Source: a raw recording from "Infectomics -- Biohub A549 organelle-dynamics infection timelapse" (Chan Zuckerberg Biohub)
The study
Live A549 human lung adenocarcinoma cells carrying fluorescent reporters are imaged in 3D over time on Mantis, a combined label-free and light-sheet microscope, to follow organelles with and without flavivirus infection. With this marker, 45 fields were filmed with Zika virus (MOI 5) and 9 in an uninfected control well.

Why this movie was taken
It is one of the Zika fields, part of a systematic collection and not chosen for what it shows. Left: fluorescence, green = SEC61B (endoplasmic reticulum), magenta = pAL17 (viral infection reporter). From general knowledge, not the record, such sensors are anchored in the endoplasmic reticulum and move to the nucleus when the viral protease cuts them. Right: label-free phase of the same field, one plane. 57 frames, 30 min apart, from 5 h to 33 h after infection, taking the archive's 'hours post perturbation' as the first frame; 0.260 µm per pixel. Nine frames are empty in the archive and shown black. Fluorescence is a projection that may not span the full cell depth, shown with gamma 0.7 and fixed contrast; the brightest parts can saturate. Bleaching, drift and focus are uncorrected.

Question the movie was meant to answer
Do the endoplasmic reticulum marker, the infection reporter and cell shape change over this period after Zika virus is added, and if so when and in which cells?

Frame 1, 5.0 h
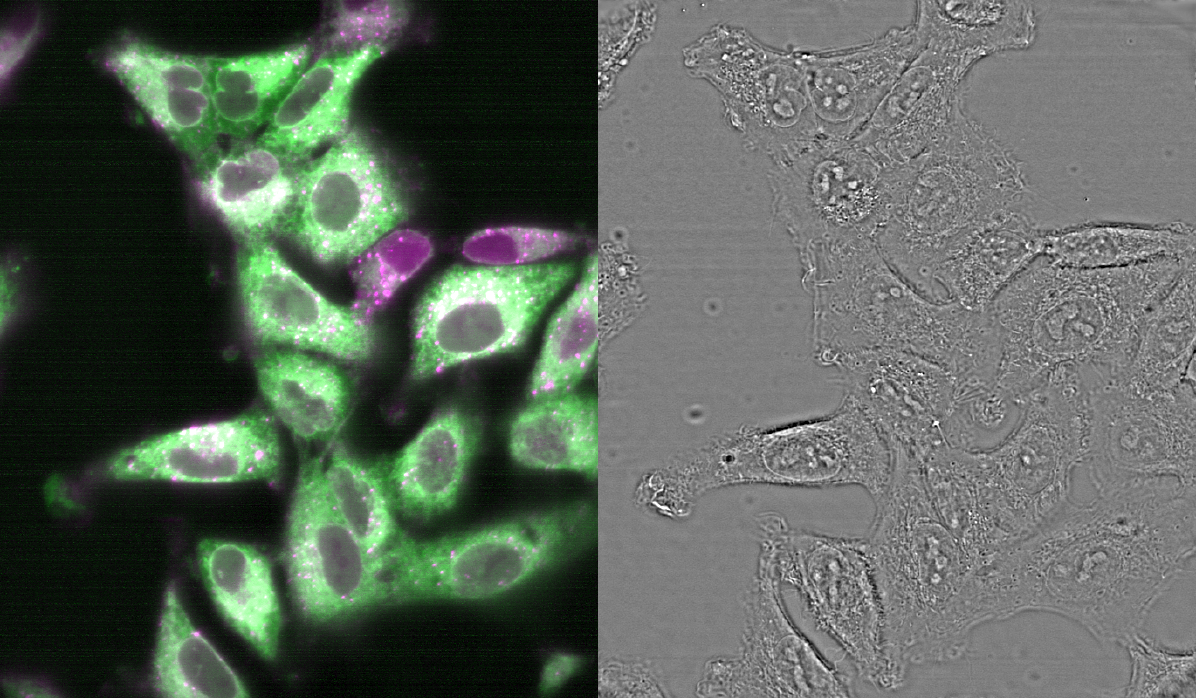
These A549 lung carcinoma cells are spread as a loose epithelial patch, each with an endoplasmic reticulum (ER) continuous with its nuclear envelope. SEC61B, part of the translocon through which new proteins enter the ER, marks this network as a dense perinuclear mass, thinning toward the cell edges, and a rim around each nucleus. Zika virus depends on this membrane: in other work its polyprotein is made and cut there by host enzymes and NS2B-NS3, and the ER is remodelled into replication compartments. The pAL17 reporter should stay on the ER until viral protease releases it to the nucleus, so the movie tests when, and in which cells, that happens.

At 5 h most cells look uninfected or too early to tell: their ER is spread through the cytoplasm, nuclei hold little reporter, and phase shows flat, attached cells with clear nucleoli. Reporter also sits in cytoplasmic puncta in many cells, possibly lysosomes or aggregates; uninfected control cells have them too, so they do not mark infection. Two neighbouring narrow cells differ, with much reporter and little SEC61B. Their nuclei look filled, but the cytoplasm still holds more: the nuclear-to-cytoplasmic reporter ratio is about 0.6-0.7, as in a similar uninfected cell. Uneven expression of the two constructs, with some projected or leaked signal, explains this better than early cleavage. Nuclear brightness alone therefore cannot be called infection; a later redistribution within individual cells would be stronger evidence.

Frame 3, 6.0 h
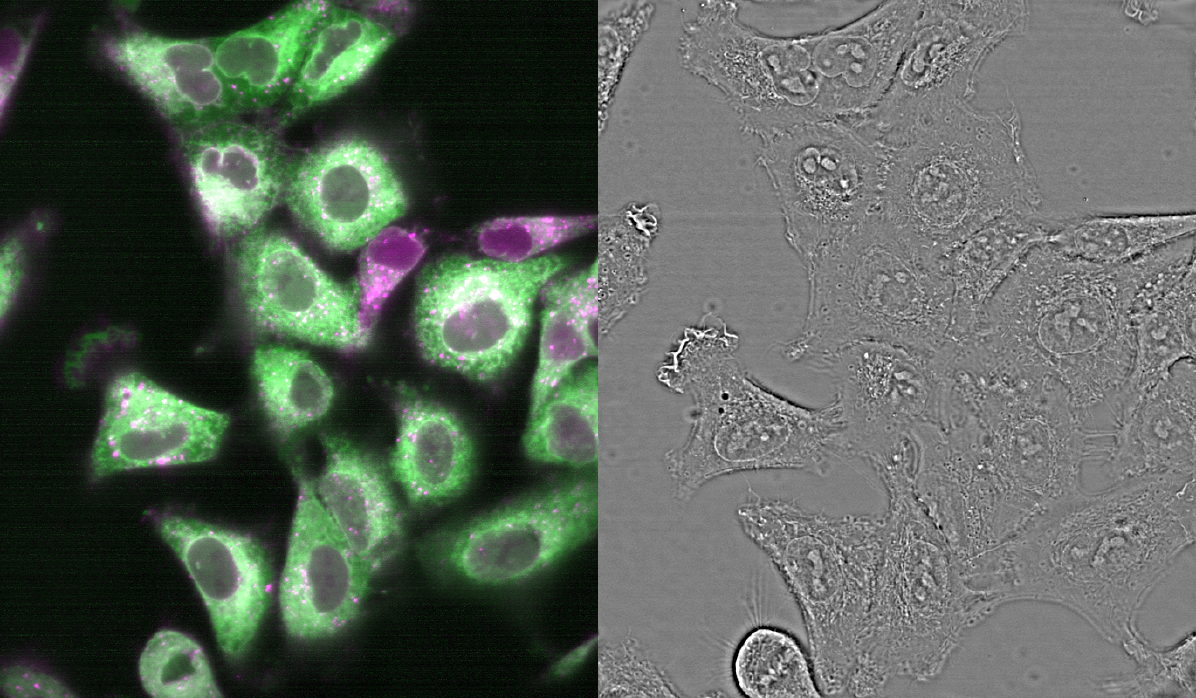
The cells are still behaving like a healthy, motile, dividing population, with no sign yet of a viral effect. The cell at the free left margin has drawn in its long body, lost its broad contact with the patch and pushed out a folded, phase-bright lamella. Its ER stays around the nucleus and is sparse in the advancing edge, as expected for a ruffling front driven by actin, which is not labelled here.

Near the bottom, a spindle-shaped cell still attached at 5.5 h is a smooth, refractile ball by 6.0 h, with fine retraction fibres anchoring it and ER surrounding an irregular cleared centre. This is probably mitotic entry; early death is less likely without blebbing, and division would settle it.

The pAL17 reporter has not newly entered nuclei elsewhere. The two narrow cells keep their nuclear signal without a clear rise, which fits a pre-existing expression difference or leakage but does not exclude earlier cleavage.

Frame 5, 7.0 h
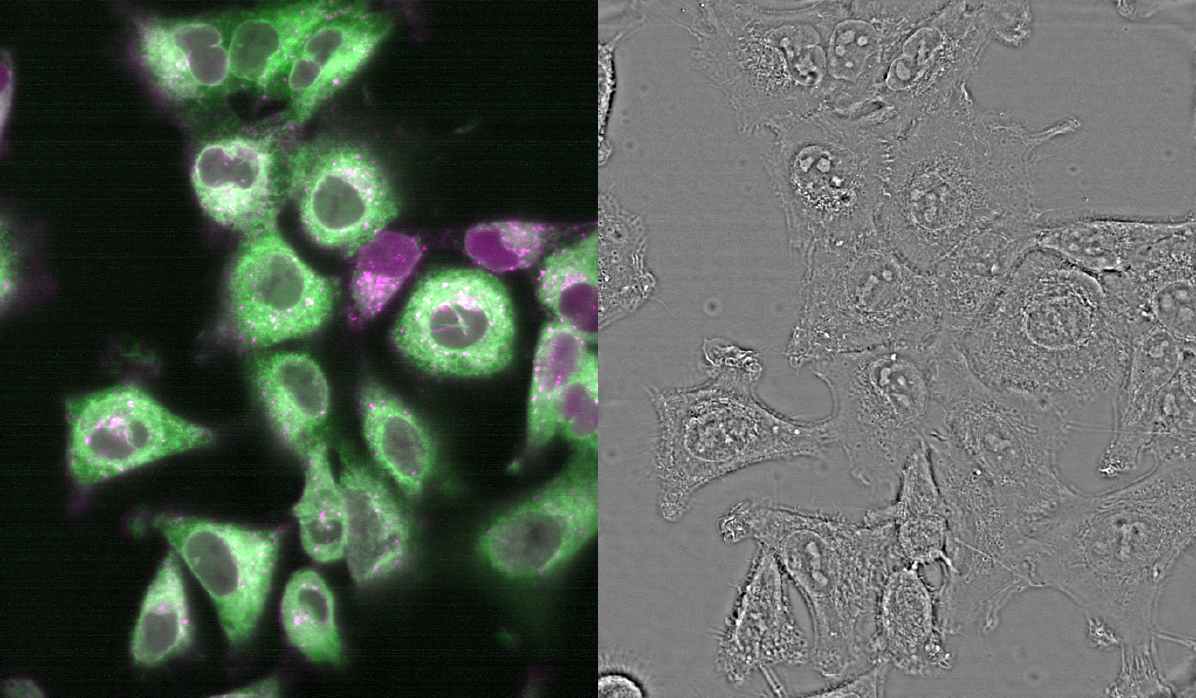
The population is still cycling, so any early viral effect has not stopped mitosis. In the lower centre, an attached cell with an intact nucleus at 6.0 h lost its smooth SEC61B-lined nuclear outline by 6.5 h, leaving an irregular cleared centre where ER was probably excluded from the chromosomes and spindle. By 7.0 h two smaller cells lie one above the other, each with a compact, ER-bordered nucleus, so the envelope probably reformed within half an hour. The ball noted at 6.0 h has given way to a spread narrow cell, supporting mitosis over death; its sister probably lies beyond the field edge.

The large round cell develops bright ER-marker folds across its nucleus and a coarser nuclear texture in phase. Prophase or deep envelope invagination could explain this; rounding would favour prophase.

Several right-edge nuclei now appear more reporter-rich. Cleavage is possible, but cells are also moving into view, so this needs to persist.

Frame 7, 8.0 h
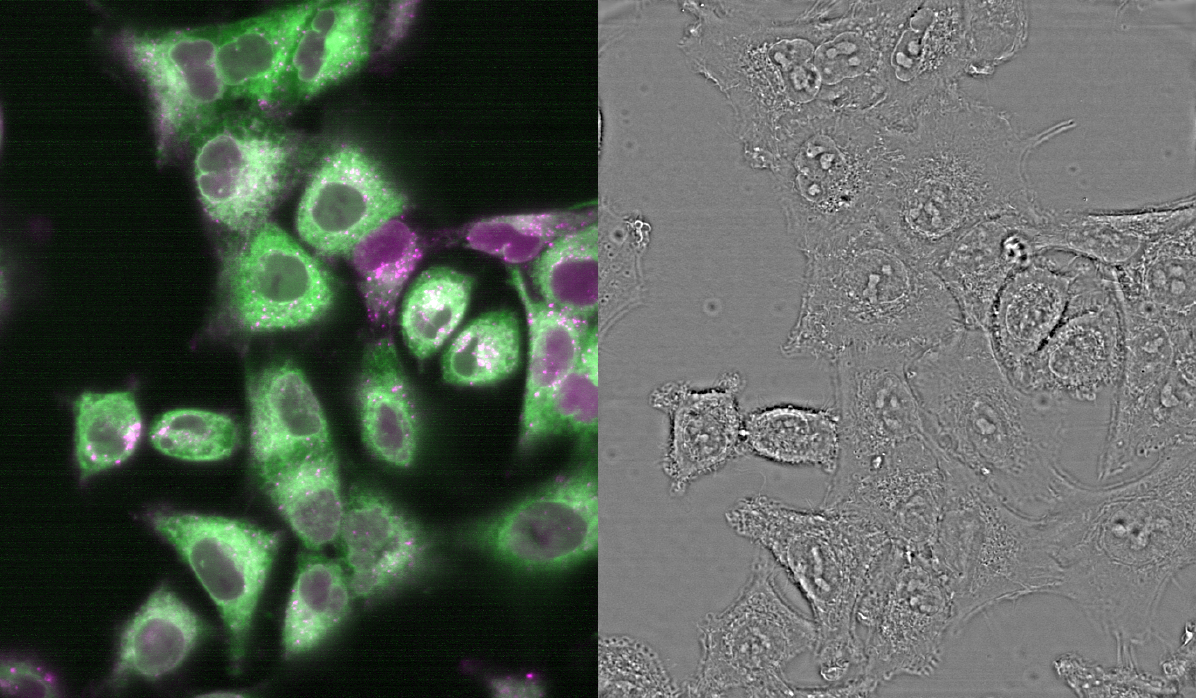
Two more cells complete mitosis, so the population is still cycling 8 h after virus was added. The large round cell and the ruffling cell at the free left margin both round up by 7.5 h. In the large cell, the ER is excluded from a narrow central bar, probably the metaphase plate; in the other, the cleared zone is less regular. By 8.0 h each has become two daughters with ER-bordered nuclei, and the left pair is still joined by a thin bridge, so separation is incomplete. This favours prophase for the folds seen across the large cell's nucleus at 7.0 h. Similar internal strands in the left cell suggest that its earlier retraction may have been partly preparation for division.

The lower-centre daughters respread and enlarge their nuclei, as expected on return to interphase.

The right-edge nuclei stay reporter-rich without a clear further rise, which does not separate protease cleavage from high expression or leakage. Reporter puncta cluster in the new daughters, probably through mitotic organelle repositioning.

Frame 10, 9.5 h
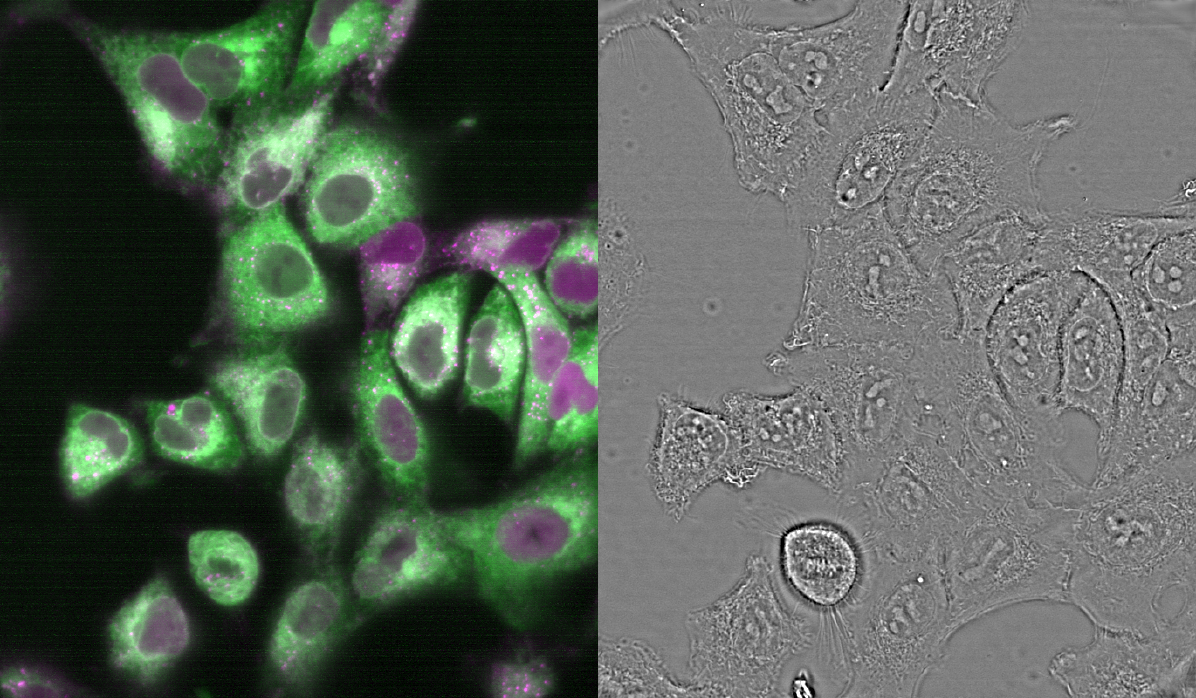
The population is still cycling at 9.5 h. The triangular cell at the lower left, flat with an intact nucleus at 8.5 h, has become a refractile ball held by retraction fibres. Its ER now surrounds a narrow cleared bar that matches a dense band in phase, probably chromosomes on a metaphase plate with the envelope already dispersed.

The earlier daughters are returning to interphase. The large cell's pair have flattened and enlarged their nuclei, which are indented beside dense ER, and their reporter puncta have spread out from tight clusters. The left pair were still joined by a bridge at 8.5 h; they now touch along broader edges with no clear bridge, so abscission is possible but not shown. One has a deeply lobed nucleus, perhaps from uneven envelope reassembly.

The first sign of reporter moving within a cell appears in the elongated cell beside the large daughters. Its nuclear-to-cytoplasmic ratio, steady near 0.6 from 6.5 to 8.5 h, reaches about 1.0 at 9.5 h, as the nucleus gains reporter and the cytoplasm loses it. Early cleavage is likely, but cytoplasmic SEC61B also dims, so flattening may contribute. Nuclear reporter also rises slightly in the lower-left spread cell. No ER collapse accompanies either change.

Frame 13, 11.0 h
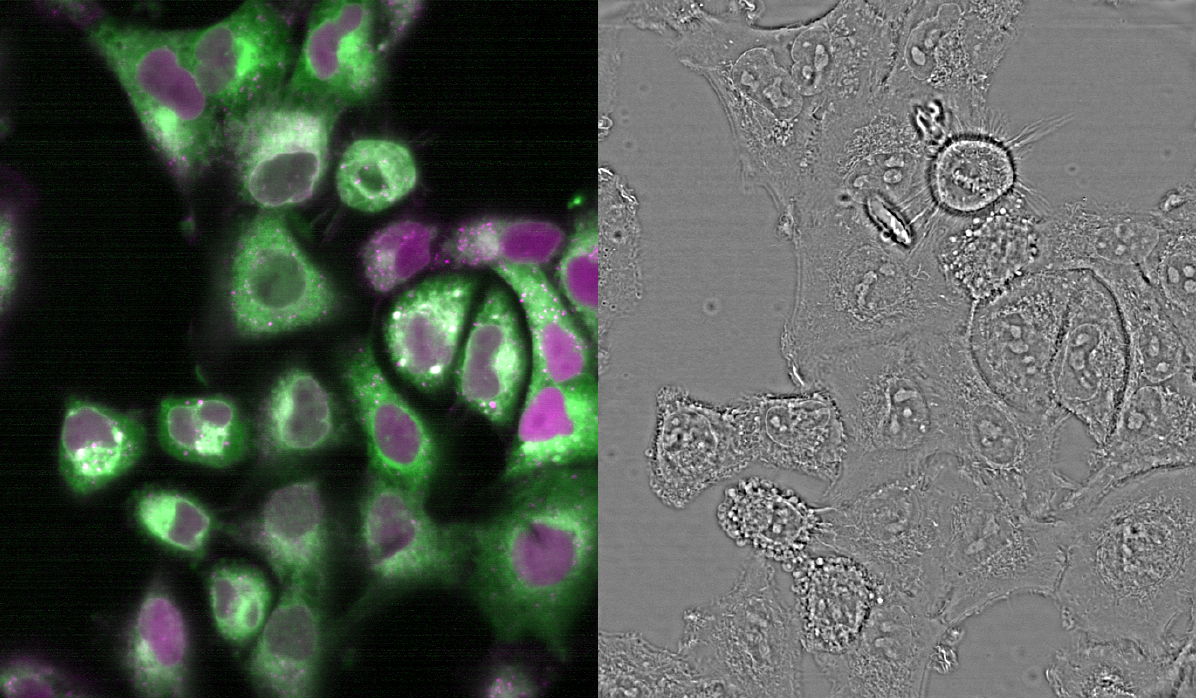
Several cells now show the first combined change that fits infection: ER gathers beside the nucleus while nuclear reporter rises. The left daughter pair build dense SEC61B masses next to their nuclei, and the upper-left cells develop similar patches. In the lower-left spread cell the nuclear-to-cytoplasmic reporter ratio climbs steadily from about 0.7 at 9.5 h to 1.1. The elongated cell beside the large daughters gives the clearest case for NS2B-NS3 cleavage: its ratio rises from 1.0 to 1.5 as cytoplasmic reporter falls by about a quarter while SEC61B there is unchanged, and its ER stays spread out. In other work a similar sensor enters the nucleus from about 8 h after dengue infection [PMC9640912], and Zika gathers ER into perinuclear replication sites; such sites are probable here, not shown.

The large cell's left daughter also forms bright cytoplasmic bodies from 10.0 h that carry both markers, possibly ER whorls or aggregates.

Division continues alongside. The lower-left ball has two daughters by 10.0 h, whose surfaces turn knobbly, probably blebbing, as their ER shifts to one side; uninfected daughters bleb too, so this alone is not a viral effect. An upper-centre cell rounds by 11.0 h, with ER around a cleared centre. A narrow, reporter-rich cell retracts with a rough surface, perhaps contracting or stressed.

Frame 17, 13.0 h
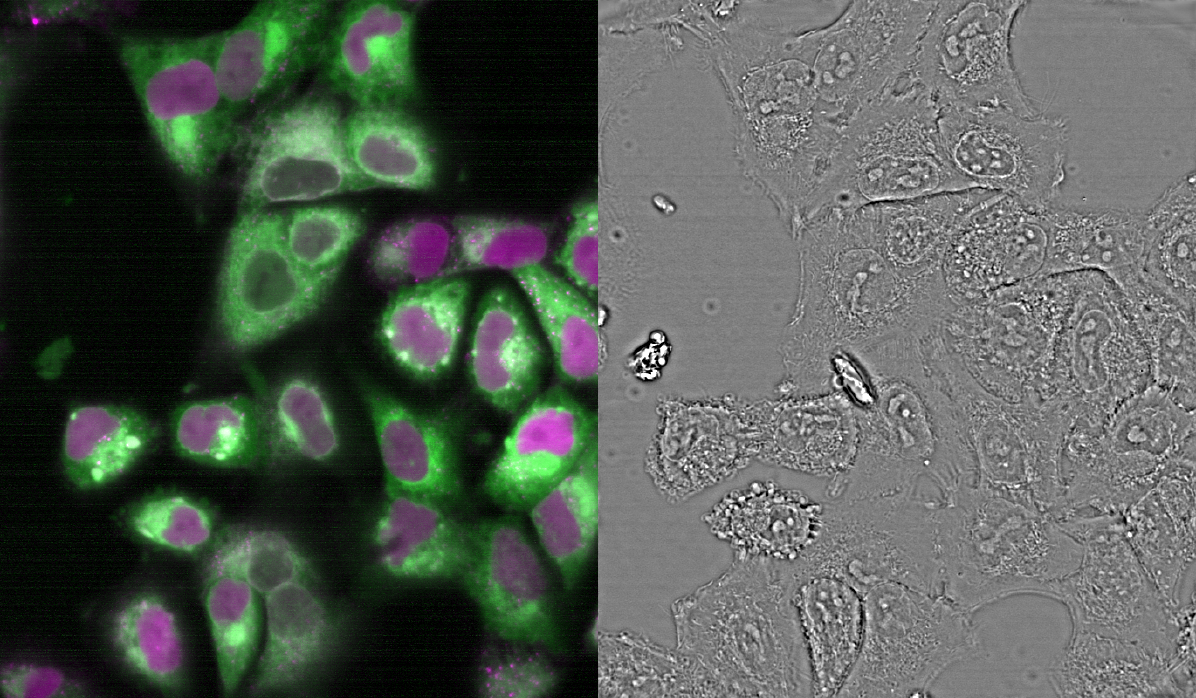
The cells now fall into two states: some concentrate ER beside a reporter-filled nucleus, while others keep a diffuse ER and little nuclear reporter. The clearest ER change is at the right edge, where one cell's SEC61B condenses into a dense mass that indents its nucleus by 13.0 h as the cell shortens. The left pair and lower-left daughters also gain nuclear reporter beside lopsided ER. The cell beside the left pair is converting gradually: its nuclear-to-cytoplasmic reporter ratio rises from about 0.5 at 11.0 h to 0.95. The two narrow reporter-rich cells, still below 1 at 11.0 h, reach about 1.25, so they too are converting only now. This strengthens the case for infection, though replication sites are not shown.

Mitosis continues even in a reporter-rich cell. The large lower-right cell retracts by 11.5 h and its nuclear reporter disperses around a dark centre, probably chromosomes after envelope breakdown. Two daughters are separating by 12.0 h, and both have reporter-containing nuclei by 12.5 h. The nuclear pool is therefore mobile and probably re-imported, which fits a cleaved reporter but also leakage. The upper-centre cell's daughters spread with much less nuclear reporter.

One knobbly lower-left daughter spreads into a spindle, and the narrow rough cell flattens, so neither surface change was committed death.

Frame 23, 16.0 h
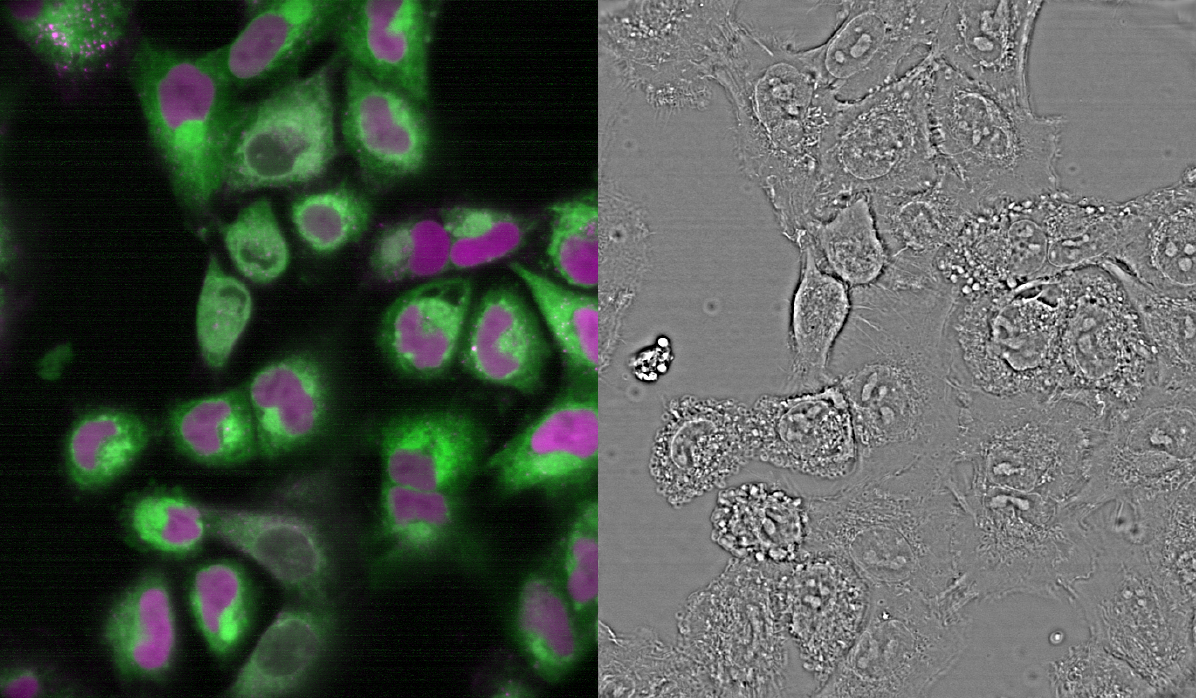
More cells now cross into the reporter-positive, ER-condensed state, and they do so gradually and at different times. The cell beside the left pair continues the shift already under way at 13.0 h: its nuclear-to-cytoplasmic reporter ratio rises from about 0.95 to 1.6 as cytoplasmic reporter falls, while SEC61B builds up into a mass indenting the nucleus. Two upper cells also gain nuclear reporter, and the narrow reporter-rich pair reach ratios of 1.6-1.8. This asynchronous conversion fits NS2B-NS3 cleavage in separately infected cells better than fixed expression differences, though leakage is not excluded.

In the right-centre pair, the ER mass stays pressed into kidney-shaped nuclei while their bright peripheral bodies shrink, so those bodies were probably transient aggregates or whorls. These cells become coarser in phase, possibly through vesicle accumulation, and by 15.5 h the left-hand one has opened an ER-free cleft beside its ER mass, matching a crescent in phase.

A low-reporter cell in the upper centre behaves differently: still flat at 15.0 h, it rounds with a cleared ER-free centre by 15.5 h and has split into two by 16.0 h. It and several other low-reporter cells are probably uninfected or at an earlier stage. The knobbly lower-left cell stays attached, with no clear death.

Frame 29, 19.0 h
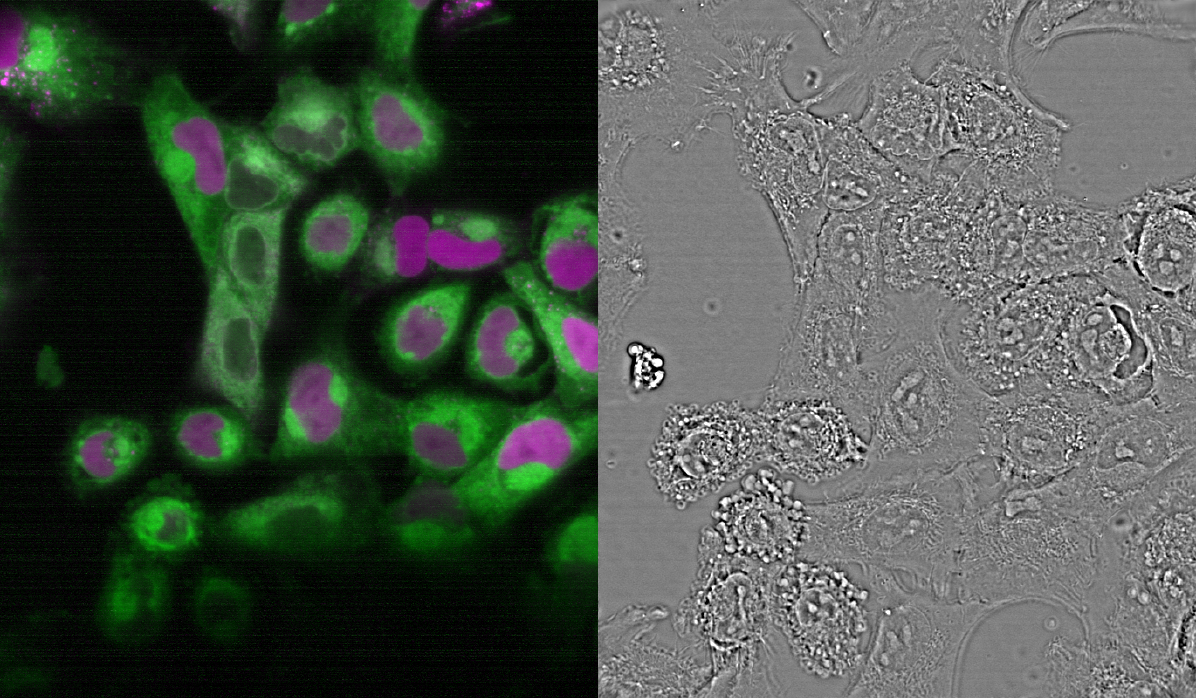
The two states are diverging further: converted cells pack their ER more tightly, while low-reporter cells keep dividing. The upper-left tall cell and the bright right-hand cell gather SEC61B into compact masses that indent their nuclei, and the cell beside the left pair now has masses on both sides. In the narrow pair the nuclear-to-cytoplasmic reporter ratio reaches about 3, mainly because the cytoplasm keeps losing reporter. This fits progressive viral ER remodelling and cleavage; in Zika-infected astrocytoma cells, a compact ER compartment likewise bends the nucleus into a bean shape [PMC8699624]. Replication sites are not resolved here.

In the right-centre pair, the left-hand cell's ER-free cleft closes by 18.0 h, while the right-hand cell opens its own from 17.5 h, crossed by thin ER strands and matching a crescent beside its nucleus in phase. Vacuolation is known in other Zika-infected cells, but the neighbour's closure makes a transient gap or local retraction likelier. Surface knobs enlarge and spread among the lower-left cells, probably blebbing, but they remain attached.

The earlier low-reporter daughters respread without gaining nuclear reporter. Another low-reporter cell above them rounds at 17.0 h and has divided by 17.5 h; one daughter's nucleus becomes lobed.

The sudden loss of reporter, and of most SEC61B, in the lowest cells at 19.0 h is probably an acquisition fault, since phase shows them intact.

